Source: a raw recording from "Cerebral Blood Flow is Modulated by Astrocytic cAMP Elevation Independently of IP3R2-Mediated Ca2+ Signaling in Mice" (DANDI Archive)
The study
The authors ask whether a rise in cAMP in astrocytes, the cells that wrap brain blood vessels, changes vessel diameter, and whether this needs calcium release through the IP3 receptor type 2. In the test mice, astrocytes carry bPAC, a bacterial enzyme that makes cAMP under blue light.

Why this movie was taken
It is one of many recordings, from the control group compared with the bPAC mice. It shows the somatosensory cortex from above in an awake female C57BL/6J mouse, about 10 weeks old, by one-photon macroscope (560 nm excitation). A red astrocytic calcium indicator brightens as calcium rises; vessels are dark and single cells are not resolved. Left: fluorescence. Right: smoothed change from the first 14 s (mid-grey none, white +20%, black -20%). Blue light is on from 14.2 to 15.2 s; the even flash then is light leaking into the camera. The clip is an excerpt (raw frames 255-704 of 1600), 0 to 89.4 s, 150 frames 0.6 s apart, each averaging three raw frames. Blood volume, movement and bleaching also change brightness; motion and bleaching are not corrected. Scale not recorded; the picture may be rotated or mirrored. Nobody chose it for an event.

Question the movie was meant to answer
In a control mouse, does cortical astrocyte calcium fluorescence change around or after the blue-light pulse, and if so when and where?

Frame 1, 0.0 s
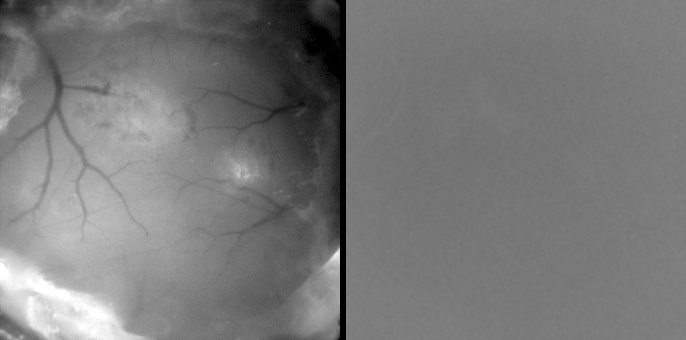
Astrocytes tile this patch of awake somatosensory cortex, their fine processes reaching synapses and their endfeet wrapping the vessels. Their calcium can rise when noradrenaline or other transmitters act on Gq-coupled receptors, making IP3 that opens IP3R2 channels on the endoplasmic reticulum; in other work, arousal and locomotion evoke such rises across wide areas of cortex. The indicator pools this signal from many unresolved cells, while branching pial vessels stand out dark because haemoglobin absorbs the light. Two mottled bright patches probably reflect denser indicator expression or altered tissue, and the very bright margins are probably tissue or material at the window edge; neither brightness by itself means high calcium.

In bPAC mice, blue light would make astrocytes produce cAMP. This control animal tests what the pulse does without that drive, whether through light, heat, visual stimulation or arousal, and how much astrocyte calcium fluctuates spontaneously.

For now, some 14 s before the pulse, the astrocyte population sits near its resting level: the change map is almost uniform and close to mid-grey, with no local focus of calcium elevation. Faint pale traces near a large branching vessel and within the larger mottled patch are more likely slight movement or a difference in vessel calibre or blood volume than astrocyte signalling.

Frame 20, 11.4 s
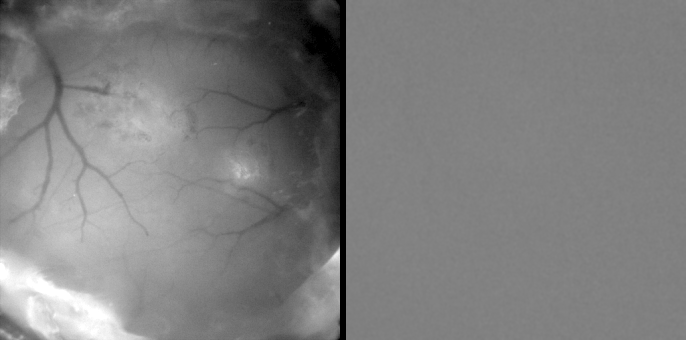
The cortex shows a brief, shared rise before any blue light, so this activity is spontaneous. Fluorescence sits 1 to 2% below the baseline average until 4.8 s, climbs to about 2 to 3.5% above it by 6.6 s, strongest beside the large branching vessel, and falls back within 1% of baseline by 8.4 s, where it stays. A weak, synchronous rise in astrocyte calcium, perhaps from brief arousal, could produce this total lift of 3 to 5%, and no front or local focus travels through it. Blood could supply part: in other work, fluorescence of a calcium-insensitive protein also rises about 1% as mice start to run, probably as blood vessels constrict (PMC12119086).

The large vessel turns pale at 5.4 s, as the rise begins, then darkens slightly at 7.8 s before fading from the change map. Its width does not change measurably, so the vessel is probably carrying less and then more light-absorbing haemoglobin, or the focus shifts slightly, rather than visibly constricting and dilating.

The larger mottled patch's core rises less than the tissue around it, suggesting that much of its brightness is static, probably autofluorescence or altered tissue. That also better explains its faint paleness at 0 s, when the surrounding cortex was slightly below average rather than truly at rest.

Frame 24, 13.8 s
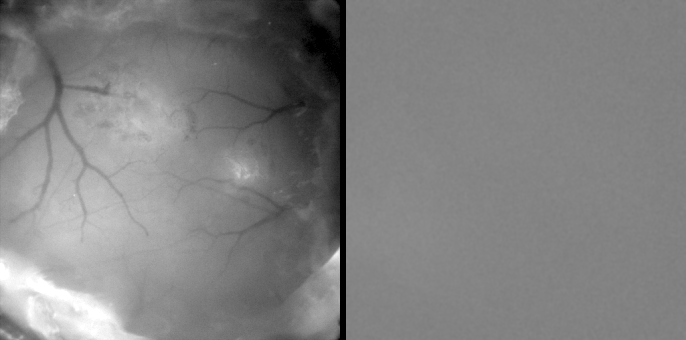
Just before the pulse, astrocyte calcium may be starting another small spontaneous rise. Fluorescence stays within about half a percent of baseline through 12.6 s. It then lifts slightly from 13.2 s and by 13.8 s is about 1% above baseline around the lower branches of the large vessel. The opposite side of the window reaches only about half a percent. The unevenness and the start before 14.2 s argue against blue-light leak as the cause.

A regional rise in arousal-linked noradrenaline could raise calcium in many astrocytes at once, but two frames of such a small change do not establish that. A fall in local blood volume, which would absorb less light, or slight movement could look the same. A faint pale trace along one branch of the large vessel at 13.2 s, gone by 13.8 s, fits a small shift or blood change.

If the rise continues after the pulse, its onset cannot be credited to blue light.

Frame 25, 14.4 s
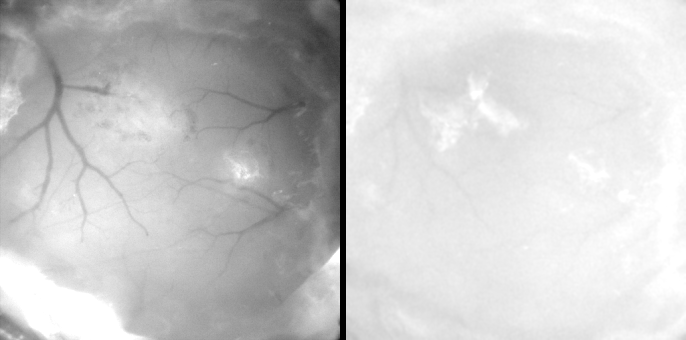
Astrocyte calcium cannot be read at this moment, because blue light is now entering the cortex and adding its own signal. Within 0.6 s the whole window rises from near baseline to roughly 15 to 20% above it, including the margins outside the cortex. IP3-driven astrocyte calcium rises usually build over a second or more and would not be expected in that marginal tissue, so this is light leaking into the camera rather than a response.

The added light still carries tissue structure. Pial vessels gain less than the cortex around them, as expected if haemoglobin absorbs blue light strongly. Parts of both mottled patches gain more, probably because altered tissue there scatters blue light or autofluoresces. This strengthens the earlier reading that their brightness is largely not calcium.

Any continuation of the small rise at 13.8 s is hidden. Some red indicators also brighten directly under blue light, so a brief residue after the pulse would need caution.

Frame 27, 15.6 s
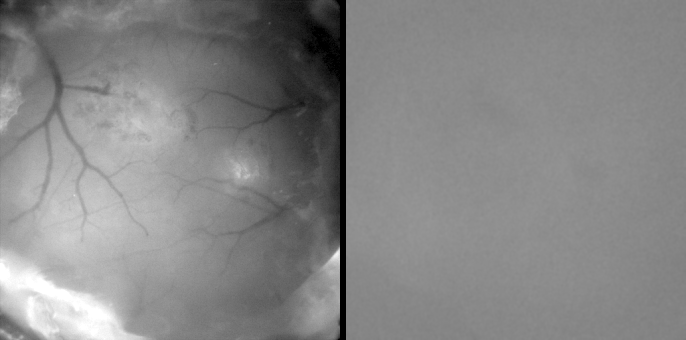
The astrocytes can be read again, and they show no large calcium response in the first moments after the blue light. Fluorescence falls from its pulse level to only about 2 to 3% above baseline by 15.6 s. The intermediate level at 15.0 s probably averages light-on and light-off raw frames, so that rapid drop is the leak ending rather than calcium being cleared into stores.

The remaining elevation is about twice the rise seen at 13.8 s, and like it is largest around the lower branches of the large vessel, so it may be that spontaneous rise continuing. Brief direct brightening of the indicator by blue light, known for some red indicators (PMC3586699), or a slight fall in blood volume could add to it. It is broad, a little weaker toward the far side of the window, with no focus or wave. Both mottled patches now change slightly less than the cortex around them, again fitting mostly static brightness.

Pial vessels leave no clear trace in the change map, giving no sign of an immediate calibre change. A receptor-driven calcium rise could still develop over the coming seconds.

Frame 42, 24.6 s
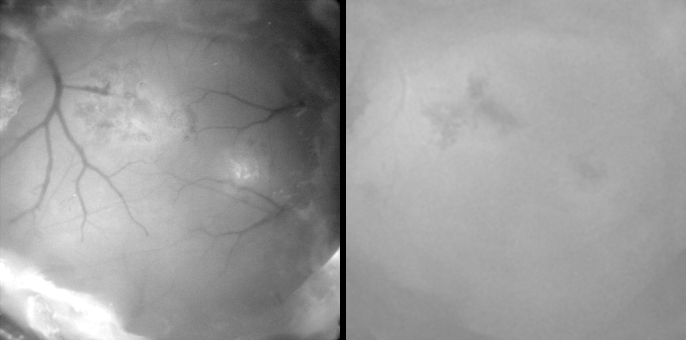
Astrocytes across the cortex are now raising their calcium together, in a rise far larger than the earlier fluctuations. The small elevation left after the pulse does not clear at first: it holds at about 1 to 2% from 16.2 to 20.4 s and eases only to about 1% by 21.6 s. The new rise then starts from 22.2 to 22.8 s, so it is a separate, much steeper event. By 24.6 s it reaches roughly 6 to 11% above baseline, strongest around the large vessel and larger mottled patch, weaker toward the far side.

The onset, 7 to 8 s after the pulse ended, is late for a direct light effect. In other work, astrocyte calcium follows noradrenaline release and even small rises in arousal, with or without movement (PMC10089924); that is probable here, but behaviour is not shown.

Parts of both mottled patches rise much less, fitting sparse responsive astrocytes there and arguing against a uniform illumination change. Reduced blood volume could still contribute. A faint dark line along the large vessel's trunk comes with a slight sideways shift and no widening, so it is probably movement rather than dilation.

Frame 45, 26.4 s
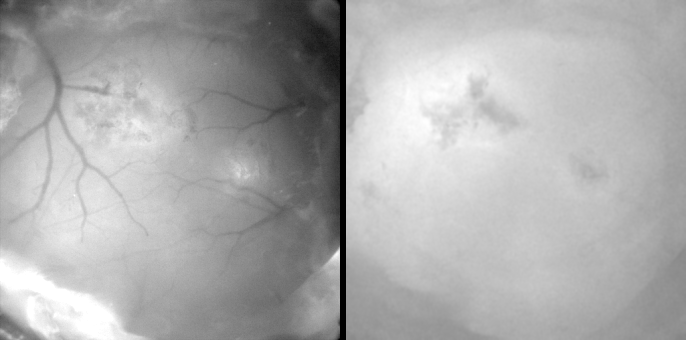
Astrocyte calcium is climbing steeply across the whole exposed cortex. The rise slows between 24.6 and 25.8 s, almost stopping on the far side, then jumps by 26.4 s to roughly 18% above baseline beside the larger mottled patch and about 9 to 11% on the far side. Such acceleration would fit IP3 receptors opening regeneratively, as released calcium helps open more of them, or a second surge of noradrenaline; the frames cannot separate these.

All regions speed up together, with no travelling front, so a shared input is more likely than spread from astrocyte to astrocyte. The cores of both mottled patches still lag while tissue beside the larger one responds most, further weakening a uniform illumination change. The margins rise slightly, probably from scattered fluorescence.

The dark trace along the large vessel fades by 25.8 s and is faintly pale at 26.4 s, which fits slight movement or a brief change in absorbing blood, not sustained dilation.

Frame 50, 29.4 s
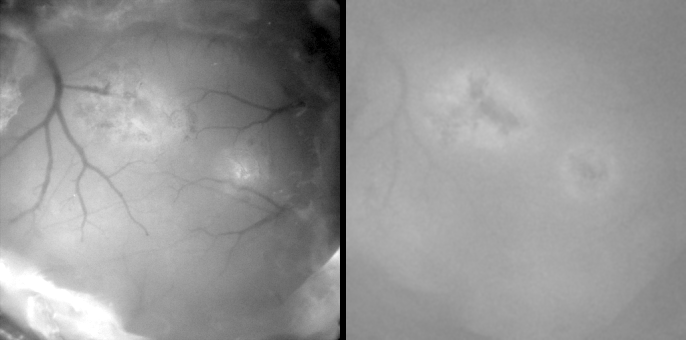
Astrocyte calcium has peaked and is already falling across the cortex. The rise crests at 27.0 s, at the map's 20% limit or slightly above beside the larger mottled patch and roughly 11% on the far side, then falls within 2.4 s to about 5 to 7% over most of the window. SERCA pumps refilling the endoplasmic reticulum as IP3 production wanes would produce such a fall.

Blood may be hastening the apparent decline. The large vessel's trunk and branches darken against nearby tissue from about 27.6 s and stay dark through 29.4 s, absorbing up to about a tenth more than at baseline even as the tissue signal shrinks. Their width only returns to its resting value, so the frames do not show the vessel dilating. More haemoglobin or less oxygen in its blood would deepen the absorption without widening, and a slight focus change remains possible; this timing alone does not show that astrocytes caused it.

Tissue around both mottled patches stays higher, near 8 to 10%, forming rims around their weakly responding cores. Astrocytes there, perhaps reactive, may clear calcium more slowly, or blood volume may change less.

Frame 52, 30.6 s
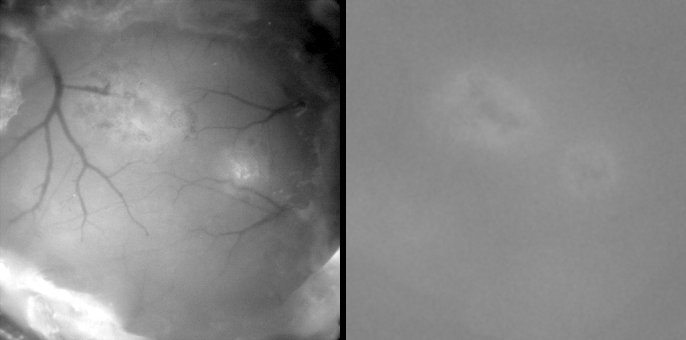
Astrocyte calcium has returned nearly to rest across most of the cortex, about 8 s after the rise first appeared. Fluorescence falls from roughly 5 to 7% above baseline to about 2% by 30.6 s. All regions decline together with no retreating front, as expected if a shared drive has ended and SERCA pumps are refilling the stores across the network.

The large vessel's dark trace weakens at 30.0 s and is essentially gone by 30.6 s. The extra absorption was therefore brief, and it faded within about a second of the tissue signal nearing rest. A passing change in the vessel's haemoglobin or oxygen would fit, as would slight movement or focus change; the vessel's width gives no sign of a dilation that then reversed. Diffuse capillary changes would leave no vessel outline and could still have shaped the decline.

The rims around both mottled patches also fall, to about 3 to 4%, but remain highest. Slower calcium clearance there is possible, though their larger peak may partly explain the residue.

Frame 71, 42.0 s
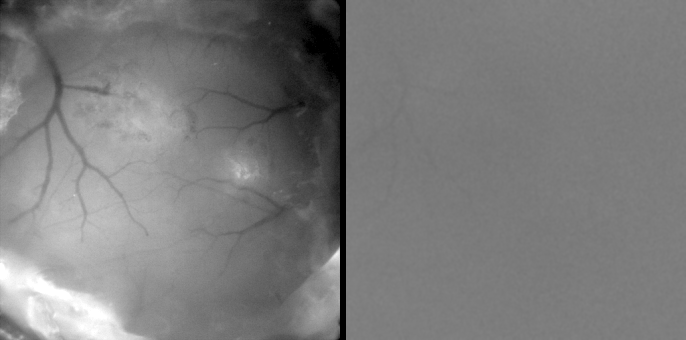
Astrocyte calcium finishes recovering, and the cortex then makes a second, smaller shared rise. Most tissue is near baseline by 32.4 s and 1 to 2.5% below it from 34.8 to 37.2 s, which could be store refilling overshooting slightly, but also bleaching or slightly more blood. The rims around both mottled patches fade by about 34.2 s, so calcium clearance there lags by only a few seconds.

From 37.8 s the whole window brightens, reaching 2 to 4% above baseline at 39.0 to 39.6 s, a lift of about 4 to 6%, and by 42.0 s it is just below baseline again. It is strongest beside the large vessel and weaker in the patch cores, which fits a weak calcium rise under brief arousal. However, the patches show only a broad, blurred lag, and tissue at the window's edge lifts almost as much, so blood or movement probably supplies part.

The large vessel's trunk and branches pale from 37.8 to 39.0 s, as this rise begins, then darken from 40.2 s and fade slowly through 42.0 s. Their absorption changes by about a tenth without measurable change in width. A brief loss and return of absorbing blood would fit; in other work, running first lowers haemoglobin in large draining veins and then raises it (PMC11931294). This vessel is not identified as a vein, and a focus shift remains possible.

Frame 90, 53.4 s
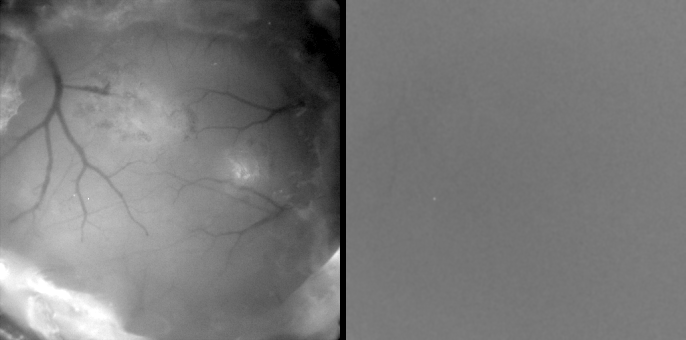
Astrocytes stay near resting calcium, with no large surge more than 20 s after the big rise peaked. The cortex sits roughly 1 to 2.5% below baseline for most of the time from 43.2 s, lowest from 46.2 to 49.8 s, when the larger mottled patch stands out faintly pale. That again fits static brightness not following a dip in the surrounding tissue. A dip this long is probably bleaching, slightly more blood or a little less resting calcium, and makes store-refill overshoot less likely as its main cause.

The large vessel pales along its trunk and lower branches from 51.0 to 52.2 s, then shows only a faint dark trace by 53.4 s, a weaker version of the pale-then-dark sequence around 38.4 to 40.2 s. The tissue lifts by about 1 to 2% at the same moment, the edges of the window included, which fits less absorbing blood better than a calcium rise. The vessel's width does not change clearly, so constriction is not shown. Movement remains possible, and two episodes do not establish a rhythm.

The isolated bright point at 53.4 s is probably a camera hit, not a cell firing calcium.

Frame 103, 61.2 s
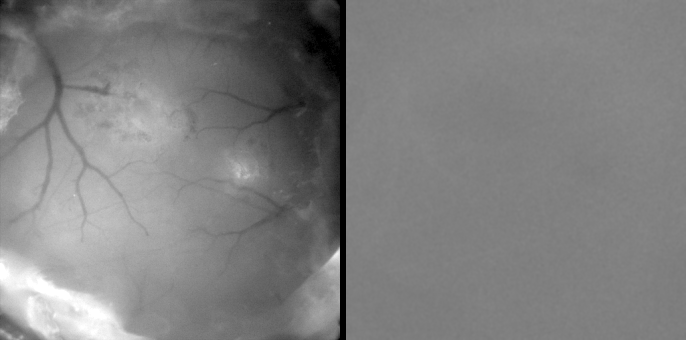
Astrocytes stay quiet until about 60.0 s, and then the cortex may be starting another small rise. Fluorescence stays one or two percent below baseline from 53.4 to 60.0 s, then lifts across the window to about baseline by 61.2 s. The cores of both mottled patches lift least and stand out faintly dark, as they did in the large event. That pattern fits a weak, shared calcium rise in the responsive astrocytes around them better than recovery from bleaching, which would not reverse this way. A single step of one to two percent is within earlier fluctuations, though, so it is not yet an event.

The large vessel's trunk and lower branches turn faintly pale at 60.0 s and remain barely so at 61.2 s. Slight constriction would lower haemoglobin absorption and could contribute to the tissue's lift, as suspected at 51.6 s; small movement is equally possible. At 46 s after the pulse, blue light is an unlikely direct cause.

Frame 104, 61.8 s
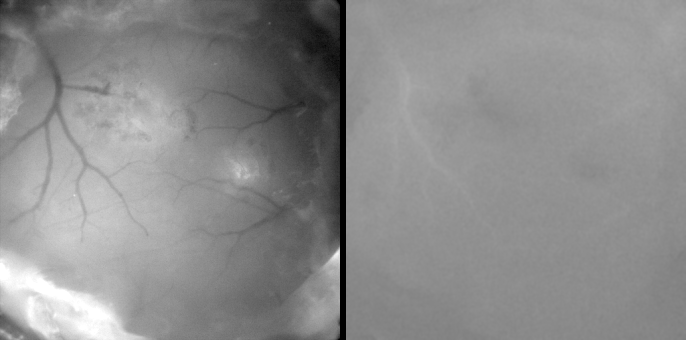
The cortex's small rise at 61.2 s is continuing, so another shared astrocyte calcium event is now more likely, though not yet certain. Fluorescence climbs in one step from about baseline to roughly 2 to 5% above it, similar in size to the brief rise near 39 s. The cores of both mottled patches lag more clearly than they did then, as at the start of the large event, and no travelling front appears. A common drive such as arousal-linked noradrenaline would fit, but the window margins lift too, so scattered light, movement or a blood change may contribute.

The large vessel becomes distinctly pale along its trunk and a lower branch, with fainter traces along finer vessels on the far side. Its trunk also looks about 6% narrower and its branches about 3% narrower, while the vessel shifts slightly sideways. Constriction is therefore possible, but movement or a focus change could mimic it. Noradrenaline can contract vascular smooth muscle, so one arousal signal could drive both changes. Less absorbing blood would exaggerate the apparent calcium rise.

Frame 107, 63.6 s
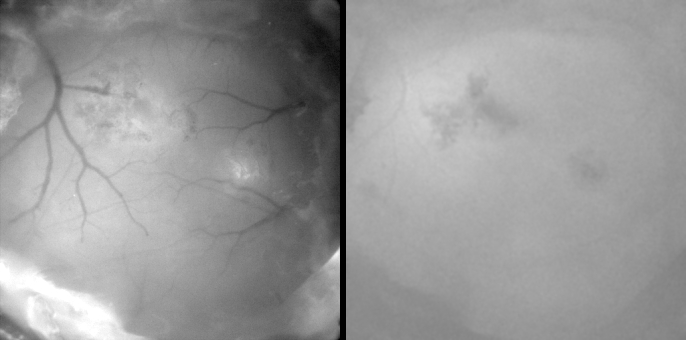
Another large shared rise in astrocyte calcium is now clear across the cortex. From 2 to 5% above baseline at 61.8 s, fluorescence climbs at each step to roughly 12% between the large vessel and the larger mottled patch and about 5 to 6% on the far side by 63.6 s. The cores of both patches lag with sharper outlines, and no front travels, repeating the layout of the first large event. The same well-responding astrocyte territories are probably being driven again by a widespread input such as noradrenaline. Recurrence this long after the pulse makes it harder to credit the first event to blue light.

The large vessel's trunk is still pale at 62.4 s, while a lower branch is already dark. By 63.0 s the trunk and branches are mostly dark, with a pale edge along the upper trunk, fading by 63.6 s. The trunk looks narrowest, by about 8%, exactly when the vessel is displaced furthest sideways, at 62.4 to 63.0 s, and both ease by 63.6 s. Constriction giving way to relaxation is possible, but the paired edges and the shift point to movement as a large part. The tissue keeps brightening after the paleness goes, so vessel narrowing alone does not explain it.

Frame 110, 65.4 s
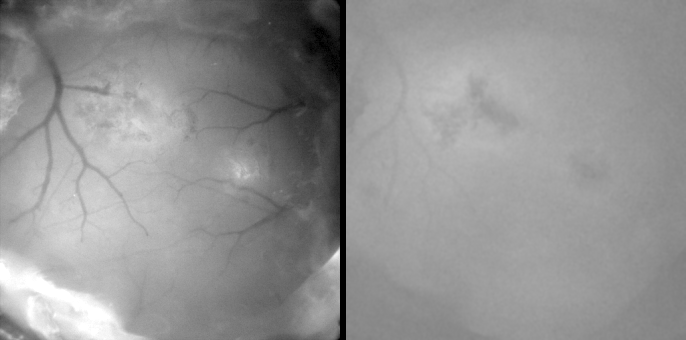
This astrocyte calcium event has crested and is starting to recover. Beside the larger mottled patch fluorescence holds a plateau of roughly 11 to 12% from 63.6 to 64.8 s, while most other cortex keeps edging up and peaks at 64.8 s, at 5 to 8%. By 65.4 s it has fallen to about 4 to 7% over most of the window. This peak is well below the first large event's, perhaps from a weaker arousal drive or less releasable calcium, though stores had over 30 s to refill. The regions now fall together, consistent with a fading shared input and SERCA uptake. Tissue around the larger patch's poorly responding core again stays highest.

The large vessel's trunk and branches become clearly dark at 65.4 s, just as the tissue signal drops. The trace was fainter at 64.8 s, when the tissue was brighter, so unequal signal gain alone does not explain it. The vessel's width does not grow, so the darkening, as at 27.6 to 29.4 s, probably reflects more haemoglobin or less oxygen in its blood rather than dilation; added blood could hasten the apparent decline. Movement or a focus change accompanying arousal remains possible, and sequence alone does not show that astrocytes cause it.

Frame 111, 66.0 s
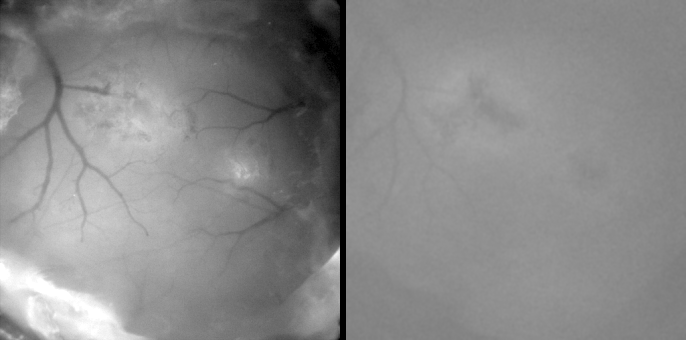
Astrocyte calcium is still recovering together across the cortex, and most of this event is now over. Fluorescence drops within one step from about 4 to 7% to roughly 2 to 4% above baseline, with tissue around the larger mottled patch still highest, near 5%. The poorly responding cores fall less than their surroundings, so their outlines soften. Added blood or dimmer illumination would probably lower both about equally, so much of the decline is probably real calcium clearance, by SERCA uptake as IP3 production wanes.

The large vessel stays dark along its trunk and lower branches, and its side branch toward the larger patch now leaves a faint dark trace too. The traces persist as the tissue signal shrinks and follow branches running in several directions without clear pale edges, which argues against a sideways shift. The vessels absorb about 6 to 9% more light than at baseline but are no wider, so more haemoglobin or less oxygen in this vessel tree fits better than dilation, and a focus change remains possible. Added blood could still contribute to the tissue's fall.

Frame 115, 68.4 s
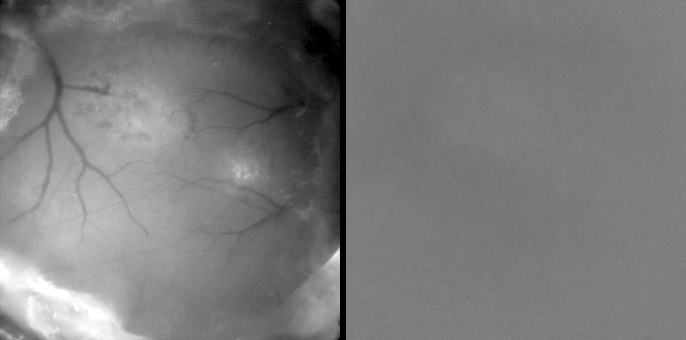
Astrocyte calcium has finished recovering from this event, and the cortex is back at the level it held before that event began. Most tissue falls from 2 to 4% above baseline to within about 1% of it by 67.2 s, then to roughly a percent below by 68.4 s. Because it already sat one or two percent low before 60 s, this need not be a true calcium undershoot; it is probably a return to a resting signal lowered by bleaching or slightly more blood. The dark cores of both mottled patches lose their outlines as the responsive astrocytes around them recover. The event lasted about 7 s, similar to the first large one despite its smaller peak, as expected if a brief shared drive ends and SERCA uptake proceeds.

The large vessel's dark trace weakens at 66.6 s and is nearly gone by 67.2 s, so its extra absorption was brief. Tissue around it stays slightly darkest at 68.4 s without a sharp vessel outline, perhaps from diffuse capillary blood, though lower calcium there could look the same.

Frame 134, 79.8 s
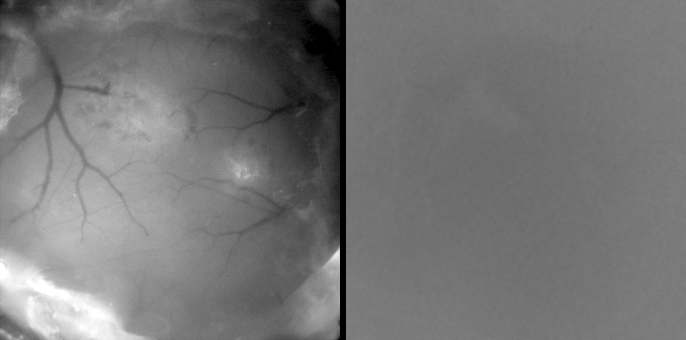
Astrocytes stay quiet after that event, and their pooled signal sinks below where it stood at 68.4 s. Most cortex drifts from about a percent below baseline to its lowest point, roughly 2 to 4% below, at 73.2 s, holds near 3% below through 77.4 s, then lifts to about 2 to 2.5% below by 79.8 s. The change is gradual and broad, with no wave or new focus of calcium.

The larger mottled patch's core dims less and stands out faintly pale, reversing its appearance during the calcium rises. The responsive astrocytes around it therefore probably carry much of the dip, through lower resting calcium or bleaching of their indicator; more capillary blood could add to it. The first large event was also followed by a dip, and the partial recovery by 79.8 s is not what bleaching alone would give, so a slow undershoot is more plausible than I allowed at 68.4 s, though bleaching is not corrected.

The large vessel leaves only a faint pale trace along one branch near 74.4 s, too slight to establish constriction, and no renewed darkening is evident.

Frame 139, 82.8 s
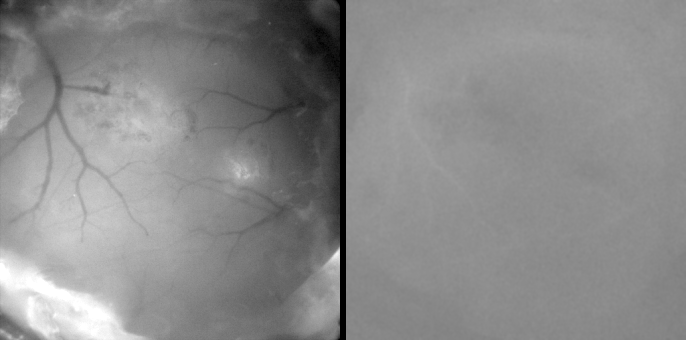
Astrocyte calcium is probably beginning another shared rise across the cortex. Fluorescence stays about 2 to 2.5% below baseline through 81.0 s, lifts slightly by 81.6 s, then climbs quickly to roughly 2 to 4.5% above it by 82.8 s. This total lift of 4 to 7% is as large as the brief rise near 39 s and still growing. The core of the larger mottled patch loses its paleness and becomes dark against its surroundings, as does that of the smaller one, repeating the layout of both large events. Another arousal-linked noradrenaline surge is probable. At over 65 s after the pulse, blue light is an unlikely trigger, so spontaneous recurrence is now the stronger explanation for all of these rises.

The large vessel turns pale along its trunk and lower branches at 82.2 s and remains so at 82.8 s, as at the previous event's onset. It absorbs about 5 to 10% less light but is no narrower yet, so less haemoglobin in its blood fits better than constriction, and it could exaggerate the tissue rise. The margins brighten too, so movement or a focus change remains possible.

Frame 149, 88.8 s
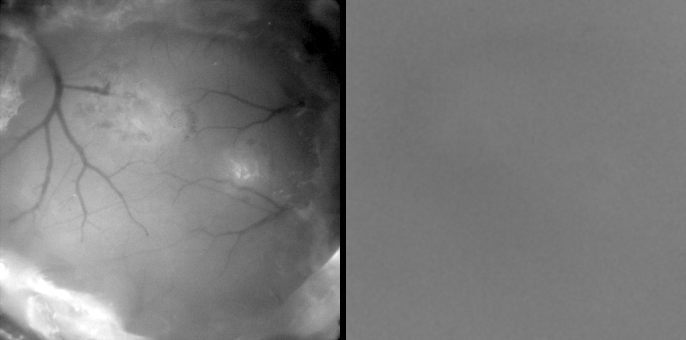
The astrocytes complete another shared calcium event, again without a travelling front, and this one has two crests. Fluorescence first reaches about 3.5 to 7% above baseline at 83.4 s, sags to about 2 to 5% at 84.6 s, and climbs again to 3.5 to 7% at 85.8 s. It then falls quickly, to 1 to 2% by 87.0 s and 1 to 2% below baseline by 88.8 s, near its pre-event level. Through the sag the cores of both mottled patches stay dark against their surroundings, so calcium in the responsive astrocytes probably does not fall much. Brief noradrenaline drive, then SERCA uptake, remains the probable explanation. The three large events shrink successively, perhaps through weaker arousal or incomplete store refilling, and their spacing (about 37 s, then about 20 s) is irregular. Recurrence favours spontaneous activity, although one pulse cannot exclude a contribution to the first.

The large vessel is pale through the first crest, turns distinctly dark at 84.0 to 84.6 s, exactly as the tissue sags, nearly vanishes from the map at 85.8 s, and darkens faintly again at 87.0 s. Extra absorbing blood could therefore have cut the sag into one calcium rise. The trunk looks about 8% narrow at 83.4 s, while displaced sideways, and then 2 to 4% wider at 84.6 to 85.8 s; slight dilation is possible there, but its branches do not widen clearly and movement during arousal could mimic it.

